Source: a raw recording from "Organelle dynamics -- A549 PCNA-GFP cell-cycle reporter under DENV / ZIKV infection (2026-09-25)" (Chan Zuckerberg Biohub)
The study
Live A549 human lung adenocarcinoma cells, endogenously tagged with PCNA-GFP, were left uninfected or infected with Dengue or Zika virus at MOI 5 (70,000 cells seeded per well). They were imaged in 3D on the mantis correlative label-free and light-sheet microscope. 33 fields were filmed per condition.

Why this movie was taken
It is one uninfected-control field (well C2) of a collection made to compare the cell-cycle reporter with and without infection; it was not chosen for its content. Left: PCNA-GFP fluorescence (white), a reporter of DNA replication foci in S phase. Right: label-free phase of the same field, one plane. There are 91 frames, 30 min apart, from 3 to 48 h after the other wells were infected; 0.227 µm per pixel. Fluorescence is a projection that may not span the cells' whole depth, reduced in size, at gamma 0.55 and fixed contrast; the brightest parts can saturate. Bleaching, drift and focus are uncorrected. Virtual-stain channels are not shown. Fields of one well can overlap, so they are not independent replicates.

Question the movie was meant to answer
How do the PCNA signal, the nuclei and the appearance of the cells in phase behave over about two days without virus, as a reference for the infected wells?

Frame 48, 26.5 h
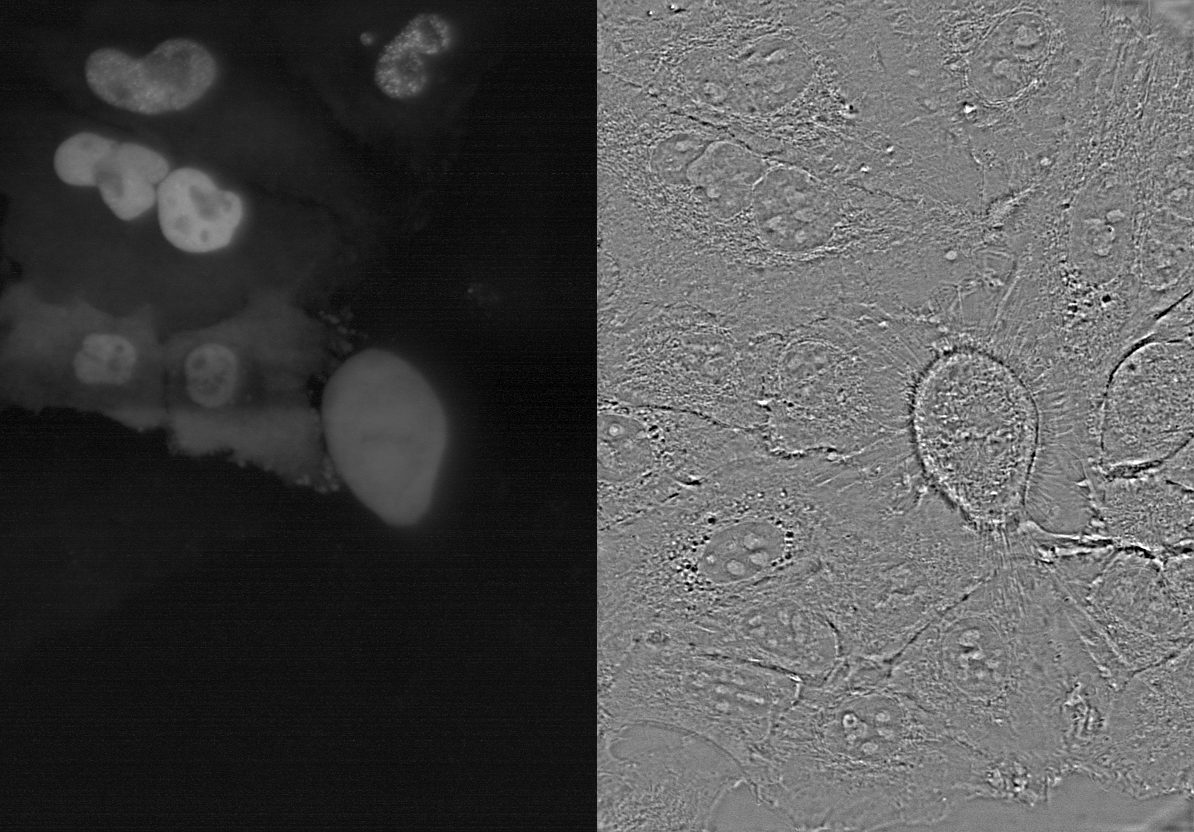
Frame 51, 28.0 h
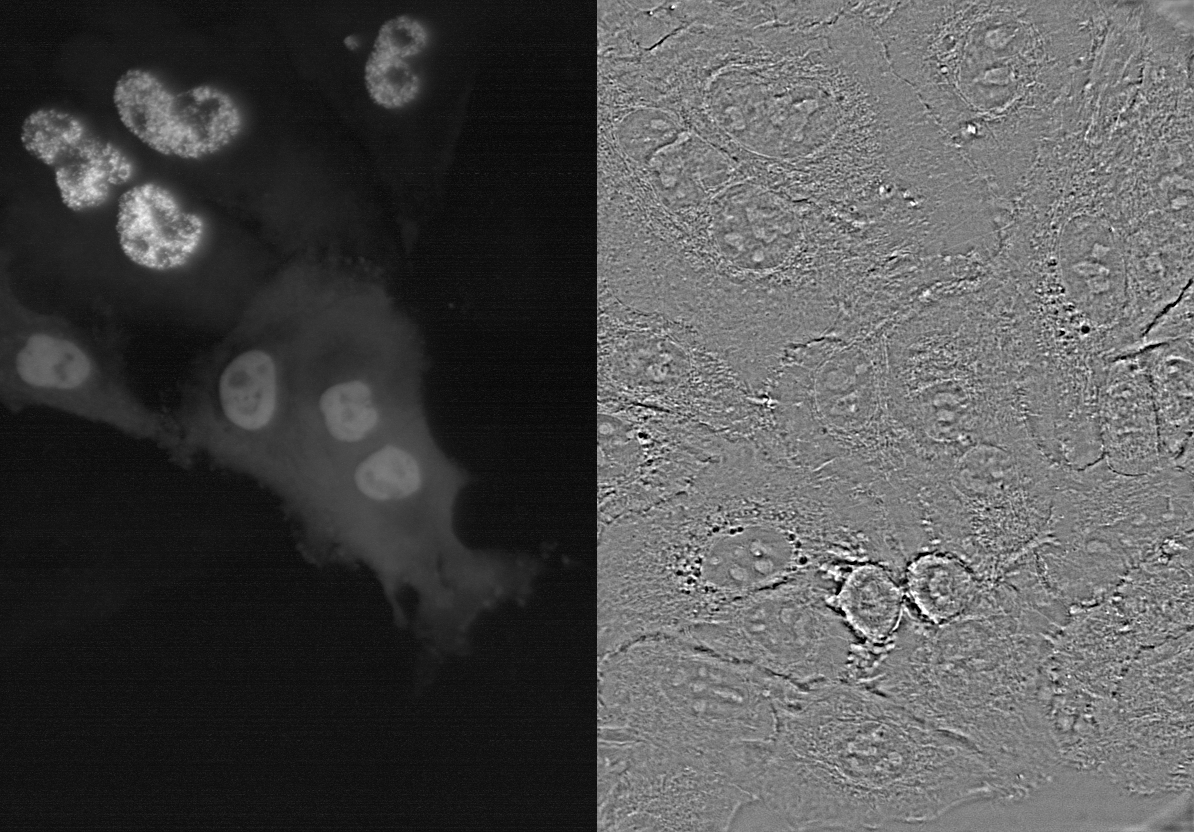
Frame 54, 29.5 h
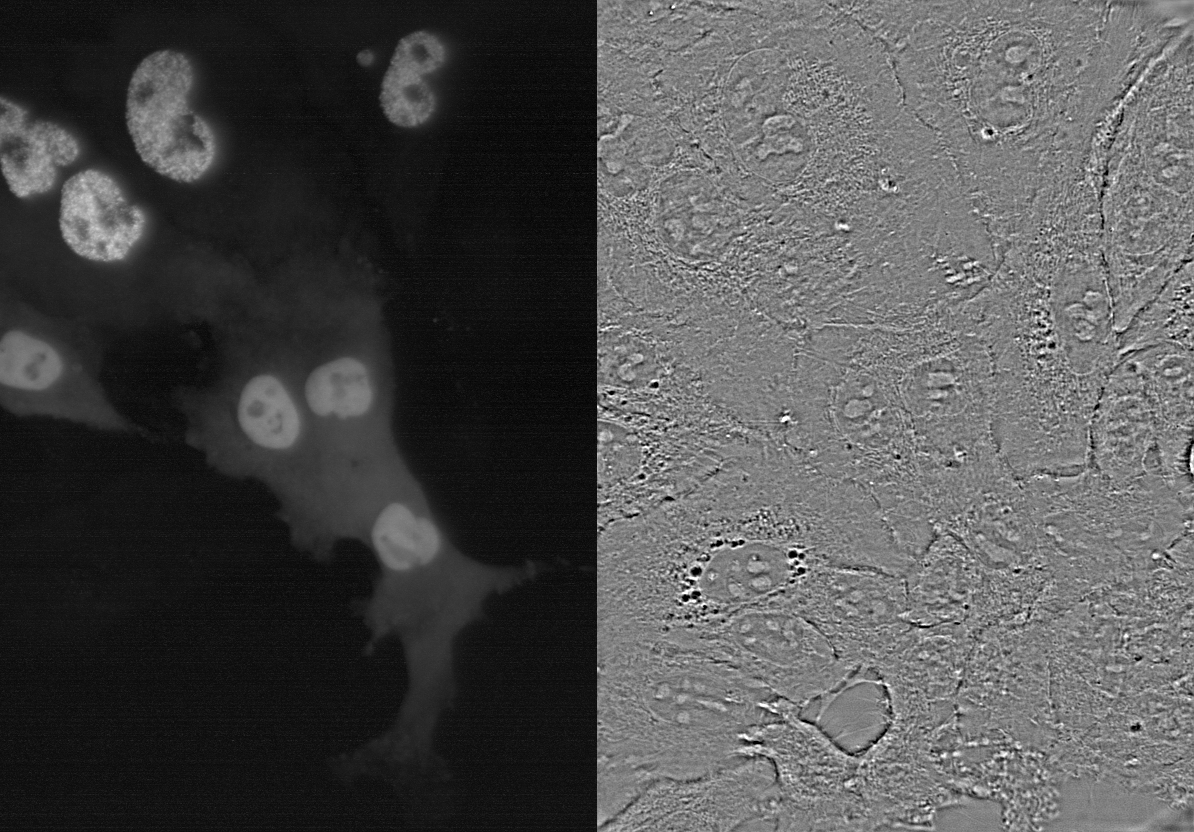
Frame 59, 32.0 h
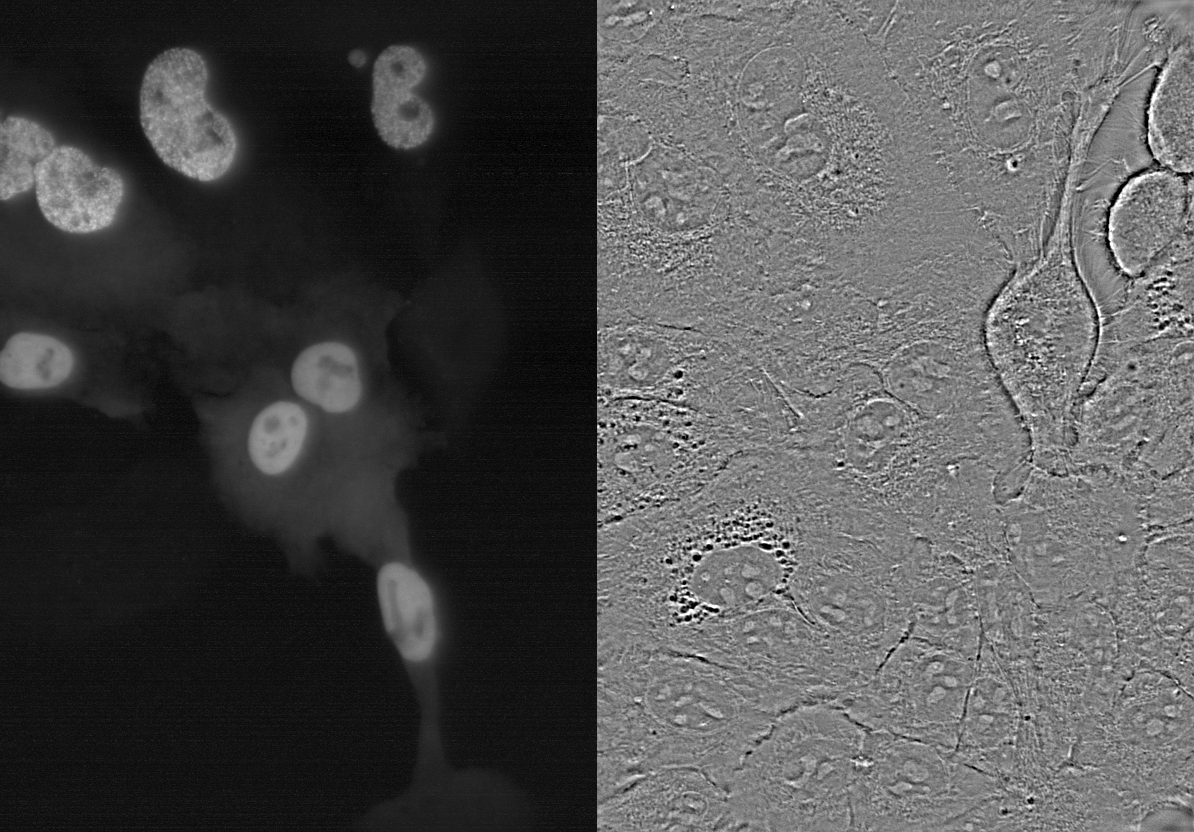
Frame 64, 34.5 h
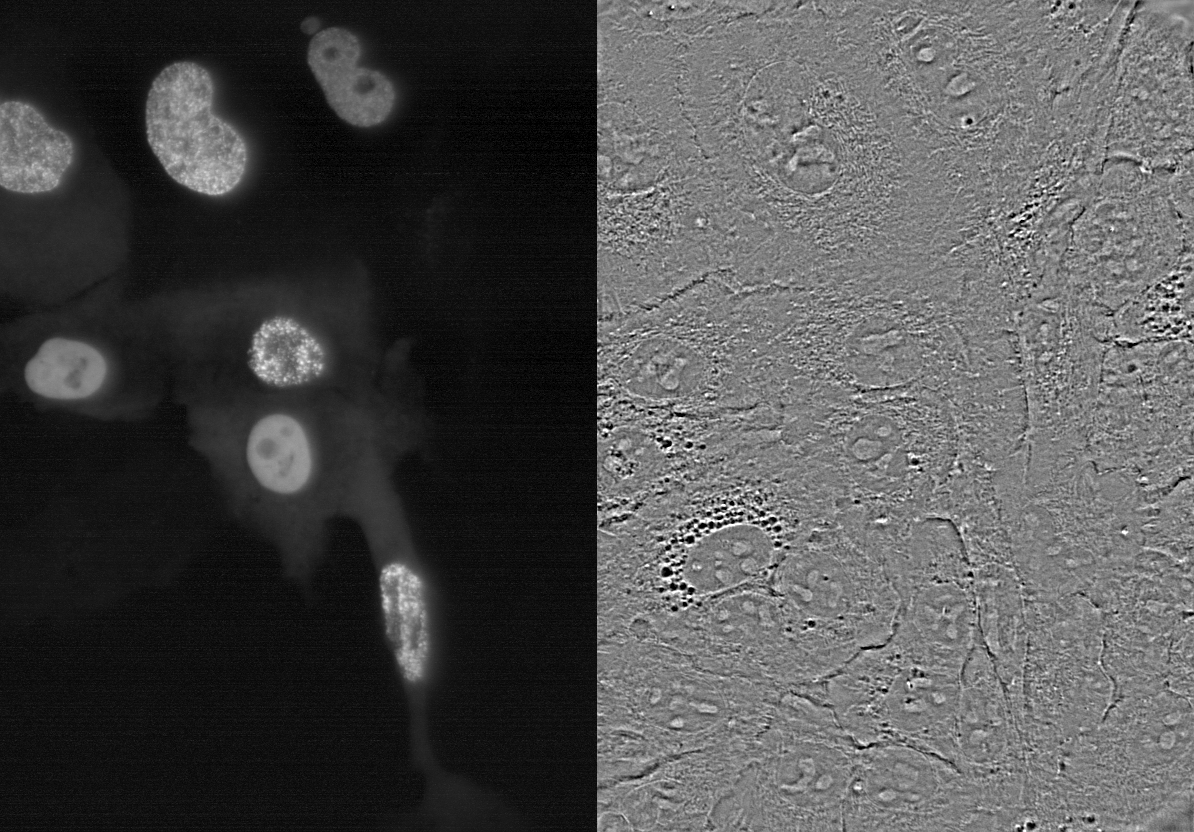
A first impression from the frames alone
A multipolar daughter nucleus enters S phase, then loses its foci without a late-S pattern or a G2-like PCNA rise. Seen: PCNA foci appear at 26.5 h, become fine by 28-32 h, fade by about 34.5-36 h, and do not return while part of the nucleus stays in view to 48 h. The normal exits here (large top cell 16-17 h, central cells 22-24 h) pass through few, large, bright foci and leave a visibly brighter smooth nucleoplasm. This nucleus shows neither and stays dim, and no mitosis follows within 12 h. Inference: S phase was aborted or stalled, or a genome with many losses was copied with weak late replication. This is a candidate for replication abandoned after chromosome mis-segregation, not simply an early S exit. A 30 min interval, low brightness and partial exit from view limit it.

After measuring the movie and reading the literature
One abnormal daughter nucleus fades out of DNA copying
After a cell split abnormally into at least three daughters, one daughter nucleus started copying its DNA, but its replication spots faded over about nine hours and, by the end of the film, had not become the large bright spots that preceded the abrupt end of copying in 17 of 17 measured comparison nuclei.

What would decide this case (DNA content, EdU, p21, damage staining, the raw z-stack) is not in the record, and it is one nucleus from one division.

A large A549 cell at the top of this uninfected field finishes S phase, rounds up and resolves at 20.5-22 h into at least three daughters, one with two nuclei. The smallest daughter has a bilobed nucleus and a micronucleus. Both acquire PCNA foci at 26.5 h, showing S entry; the micronucleus loses its foci by about 29 h.

In 17 of 17 comparison exits from five uninfected movies of the well, focus contrast peaks at 0.24-0.38 at the end of S phase, when foci are large and bright, then reaches the smooth level within 0.5-1.5 h. They were chosen by eye and are not an unbiased rate. A check shows the same in a multinucleate cell. The target does the reverse: contrast is greatest at onset (0.24 at 27 h), takes 8.5 h to fall from 0.20 to 0.11, and stays near 0.10. Its mean PCNA doubles by 32 h, then nearly halves by 47 h. Sister UL climbs about fivefold and still replicates at 48 h, so multipolar origin alone does not dictate the fade.

Corrections to the first report: foci fade and do not stop at 34.5-36 h; there is an early PCNA rise; absence of mitosis means little, because UL is also slow. Weak grain remains at 48 h, but most measures of it overlap the same nucleus in G1, so exit, arrest inside S phase and very slow replication are not separated.

Could the projection do this? It may miss depth, and shading at the top edge probably exaggerates the brightness fall; clipping from 38 h spoils integrated values. It is unlikely to make the contrast decline, which precedes clipping, while nuclear edges stay sharp and the mother's late foci were plain at the same edge. Thirty-minute sampling is fine enough for a late stage lasting hours.

The favoured explanation (about 45%) is replication run down before late S in a probably aneuploid daughter. Aneuploidy, damage, incomplete DNA and p53-p21 are inferred. Main rival (25%): very slow S phase with late S beyond the film; then replication completed without visible late foci, loss of a tagged allele, artefact.

No paper accompanies the record. Nearest known work is abnormal first S phase after genome doubling (PMC8986533), with withdrawal after incomplete replication, multipolar progeny that do not re-enter the cycle and frequent nullisomy. What is left is one well-resolved time course, with no repeat seen in five other movies, where no matching multipolar division was found.

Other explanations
1. Very slow S phase at low PCNA, late S beyond the film. For: UL, same division, is also slow (at least 21.5 h; comparison nuclei with a usable onset mostly 12-17 h); weak grain remains. Against: contrast near G1 level for about 10 h; grain metrics overlap G1. About 25%.
2. Replication largely completed with few or weak late foci (lost late-replicating chromosomes or altered timing), then arrest. For: fading lasts about a normal S length; nucleus grows. Against: no abrupt exit, PCNA falls continuously. About 15%.
3. Missegregation loss of a tagged PCNA allele, GFP diluted by untagged PCNA. For: low and falling signal. Against: signal rose 2.6-fold at 26-32 h (import or synthesis not separated); dilution alone should preserve relative contrast. Tagged-allele number unknown. About 8% as main cause.
4. Optical or projection artefact: edge shading, incomplete depth, focus drift. For: shading likely, projection depth unknown. Against: sharp edges, relative metric, decline before clipping, T0 late foci at the same edge. About 7%.

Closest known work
Nearest: PMC8986533 (opened at passages): newly tetraploid RPE-1 cells do not scale replication factors, have fewer PCNA foci, altered PCNA dynamics and damage in the first S phase. Same: abnormal PCNA foci in the first S after a ploidy error. Differs: induced tetraploidy; passages read do not describe a multipolar daughter fading out of S.
PMC8922273 (opened): after long CDK4/6 inhibition many cells fail to complete replication and withdraw in a p53-dependent way; replisome components including PCNA are reduced. Differs: drug-induced, FUCCI-based.
PMC9511499 (opened): replication stress sends PCNA-reporter RPE cells out of the cycle, mostly from G2, with p21. Differs: no multipolar division.
PMC6422193 (opened): none of the cells from multipolar or abortive divisions re-entered the cycle during filming. Differs: H2B marker, no PCNA foci described, so S entry and its loss were not resolved.
PMC2289843 (opened): multipolar mitoses give near-random segregation and frequent nullisomy; daughter survival called largely unexplored.
PMC3447815 (abstract only): early/mid/late S staging by endogenous PCNA.
Left as new: one PCNA time course of a spontaneous multipolar daughter that enters S and fades without a late peak.

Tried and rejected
Global bleaching (sister brightens). Saturation and repeated frames (none found). Pure edge shading (relative contrast and in-view lobe also fall; T0 late foci visible at the edge). Integrated PCNA as a DNA-completion readout: rejected, clipping and projection. Persistent late foci: tested by skewness, p99, relative SD and registration correlation; not established, since only skewness differs from own G1 and T0 in G2 is also slightly positive. First segmentation fragmented nuclei, replaced by per-nucleus tracking; tracks D3, D4 and M sister R unused (merging or edge loss). Some onset estimates in a check (0.5 and 8.5 h) are tracking or threshold errors and were not used.

